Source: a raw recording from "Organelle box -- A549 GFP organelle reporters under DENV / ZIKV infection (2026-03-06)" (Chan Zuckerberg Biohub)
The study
Live A549 human lung adenocarcinoma cells, each well carrying one GFP-tagged organelle marker, were imaged in 3D every 6 h on a spinning-disk confocal in four conditions: two uninfected wells, one with Dengue virus and one with Zika virus. The collection allows organelles to be compared across conditions over time.

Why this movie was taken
It is one of 16 uninfected control fields with this marker, here from well A2; it was not chosen for what it shows. Left: GFP-tagged TOMM70, marking the mitochondrial outer membrane, as a maximum projection that may not span the cells' whole depth (gamma 0.7, fixed contrast; the brightest parts can saturate). Right: label-free phase reconstructed from brightfield, one plane. Scale 0.353 µm per pixel. There are only 4 frames, at 0, 6, 12 and 18 h after the first; filming began a few hours after virus was added to the infected wells. The frame listed as 3 is black because no cells were in focus; whether counting starts at 0 or 1 is not stated. Cells can move, divide or detach unseen between frames. Bleaching, drift and focus are uncorrected. The machine-predicted nucleus and membrane channels are not shown.

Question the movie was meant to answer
Without virus, what do the mitochondrial network, cell shape and cell number look like over 18 h, and do they change?

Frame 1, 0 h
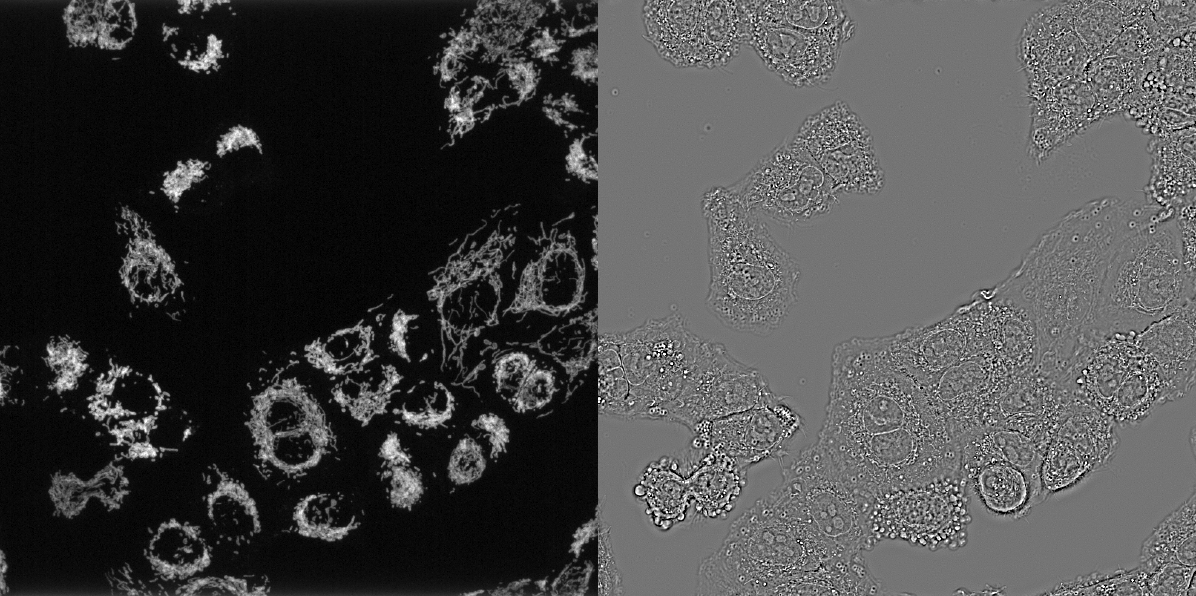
These are A549 cells, a lung adenocarcinoma line with epithelial character, growing as islands with open substrate between them. TOMM70 sits in the mitochondrial outer membrane, where it receives chaperone-bound precursor proteins, especially inner-membrane carriers, for import. It is also known to link the RNA sensor adaptor MAVS to antiviral signalling, but here its GFP tag serves as an outline of the mitochondria. Their network is normally set by fusion, fission and transport along microtubules. Without virus, this field asks how far network, cell shape and number drift on their own over 18 h.

The culture looks alive and varied. Broad, thin cells at the island edge spread long, separate tubules into their cytoplasm, while many compact cells pack mitochondria around the nucleus or into a cap on one side. In the small chain of cells in open space, two carry dense one-sided caps and the third has a tubular network around its nucleus and into a tapering end, so neighbours differ without infection. One pair of rounded, granular lobes joined at a narrow waist, with TOMM70 in both, is probably finishing division. A nearby rounded cell could be mitotic or loosely attached, and a heavily granular, knobbly-edged one may be stressed; one time point cannot decide.

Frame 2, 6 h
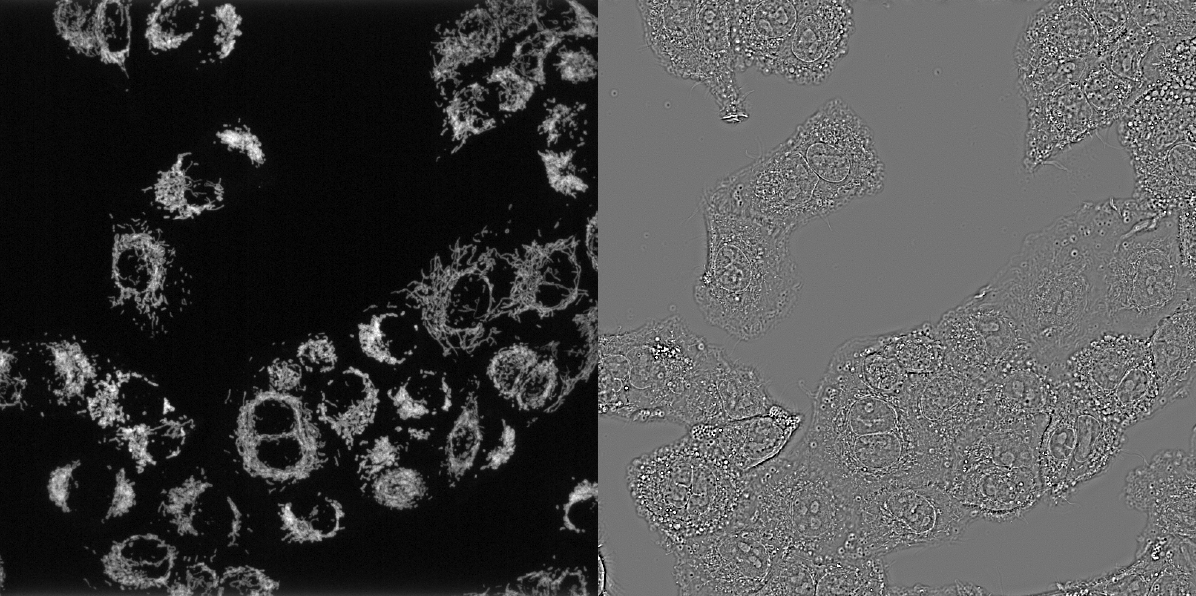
The culture keeps growing, cells covering about 61% of the field instead of 55%, and mitochondrial arrangement shifts with individual cells rather than toward one common state. The pinched pair has flattened into granular cytoplasm that closes most of the gap between the left and lower islands. Its TOMM70 forms two caps facing away from each other outside two adjacent nuclei, as expected for daughters, because in other human cells mitochondria extend away from the division plane late in cytokinesis (PMC4538849). A fine line runs between the nuclei, but touching nuclear envelopes could also make it, so a binucleate product is not excluded. Near the island edge, a ring-like network has given way to two small matching ones in two compact, granular cells, probably daughters of a division missed between frames.

The rounded cell has flattened with one nucleus and the same swirled network, so it was probably not dividing. The knobbly cell has also flattened around the same crescent, so its blebbing was reversible; its single nucleus gives no sign of a recent division. The large binucleate cell keeps a mitochondrial strand between its nuclei. In the open-space chain, one cap has opened around its nucleus while the other persists. The tapering cell has withdrawn mitochondria from its extension, although its cytoplasm still reaches there and now joins its neighbour broadly. Edge cells remain tubular, with no general fragmentation.

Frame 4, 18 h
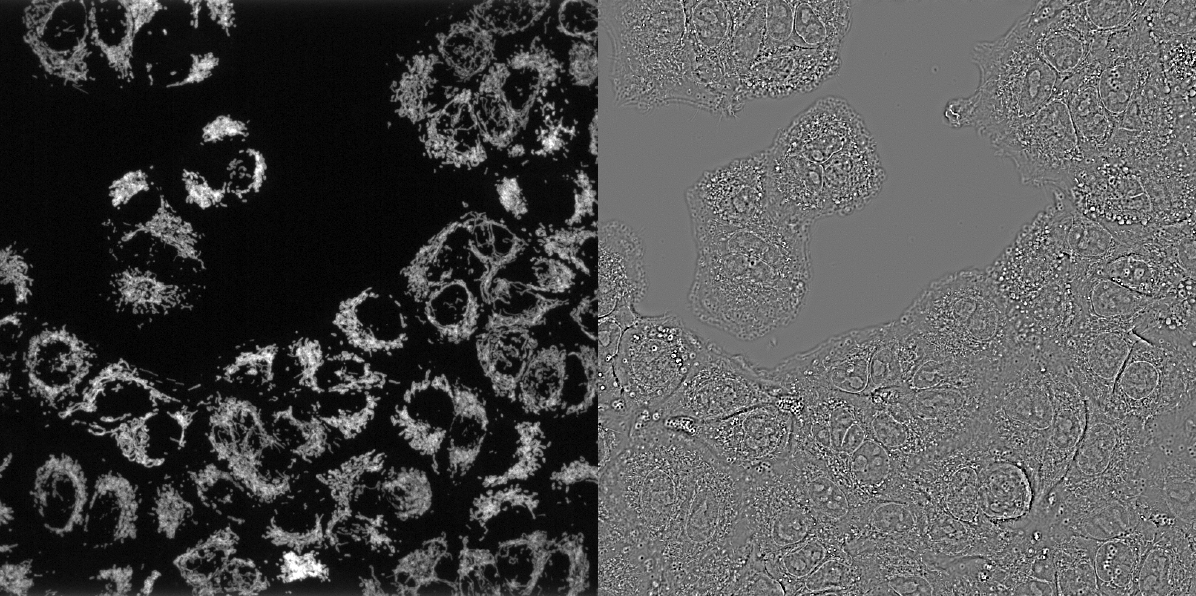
The uninfected culture keeps proliferating, and its cells use the new numbers to cover open substrate rather than to pack tighter on average. Over these 12 h the covered area rises from about 61% to 79% of the field, and a by-eye count of nuclei from about 45 to 60, so the average area per nucleus stays near 590 µm². The lower island has filled the substrate along its lower side, and the upper-right island has advanced and merged more broadly with the main sheet. Migration may contribute there, but the open-space cluster is isolated at both times and has gone from three nuclei to at least five, so division is the simplest explanation. The former pinched pair now has separate TOMM70 networks beside two nuclei, which strengthens the reading as daughters.

Mitochondria remain mixed. The wide tubular fans at the edge are gone and curved bundles occupy that place, either because those cells contracted or divided or because more granular neighbours moved in. The binucleate cell's double ring is no longer recognisable; closely pressed nuclei inside a shared meshwork lie near its old place, but its fate is unknown. A compact cell with a swirled network again looks rounded where the earlier one flattened, around an interphase-like nucleus, so this is probably a cell that rounds without dividing. One TOMM70 mass is bright enough to saturate, yet it lies in flat cytoplasm beside a nucleus, so it is more likely a dense or strongly expressing cap than a rounded dying cell. There is no culture-wide fragmentation or cell loss.

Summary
Uninfected A549 cells proliferate and spread into free substrate. Mitochondrial layout differs between neighbours and changes as cells divide, flatten and move, with fusion, fission and microtubule transport probably doing the remodelling. TOMM70, an outer-membrane import receptor, here outlines the network.

At 0 h, islands are separated by open substrate. Spread edge cells hold long tubules, while compact cells gather mitochondria around the nucleus or in one-sided caps. One pinched pair is probably ending division.

By 6 h, the pair has flattened, with two opposed TOMM70 caps, and has closed most of the gap between the left and lower islands. A rounded cell and a knobbly-edged cell have also flattened, each with one network, and two small matching networks suggest an unseen division elsewhere.

By 18 h, the lower island has filled its open substrate and the upper-right island has joined it more broadly. The edge's wide tubular fans are gone, with curved perinuclear bundles in their place. An isolated cluster has gone from three nuclei to at least five, so division is the likely main source of new cells, with migration contributing elsewhere.

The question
The movie answers partly. Without virus, mitochondria remain mixed, as tubules, rods, rings and caps, at 0, 6 and 18 h. Typical tubule segments stay near 2 µm in the projection, and no culture-wide fragmentation or collapse appears. Separate islands become a more continuous sheet: covered area is about 55%, 61% and 79% of the field. Nuclei counted by eye are about 42, 45 and 60, with some outlines uncertain and some cells possibly entering from outside. Average area per nucleus therefore hardly changes, so the field fills up without clear compression of its cells. Three other uninfected fields, two of them from another well, also gain cover over 18 h. The 12 h frame is the black one, so lineages and timing are lost, and projection depth limits fine network comparisons.

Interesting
1. Mitochondrial caps: one open-space cell keeps a one-sided cap at 0 and 6 h while its neighbour's opens around the nucleus, and similar caps are present at 18 h. These could mark polarity around the centrosome, or simply thicker cytoplasm. The caps are clear; their cause is uncertain. Label centrosomes and microtubules, depolymerise microtubules, and image full depth every few minutes.

2. Shared network in a binucleate cell: mitochondria encircle and separate two nuclei at 0 and 6 h. At 18 h that pattern is gone, though closely pressed nuclei in a shared meshwork lie nearby. This could reflect failed cytokinesis followed by reorganisation or division. I am fairly confident it was binucleate, but not of its fate. Add membrane and DNA labels and track it.

3. Rounding and blebbing without division: the knobbly cell at 0 h had one nucleus and an ordinary perinuclear TOMM70 crescent, and had flattened around that crescent by 6 h. A nearby rounded cell flattened too, keeping one swirled network, and a rounded cell with a similar swirl is in the same place at 18 h. This argues against ongoing death or mitosis and may reflect temporary cortical contraction. Confidence is moderate, assuming they are the same cells. Test with fast imaging, a caspase reporter and myosin inhibition.

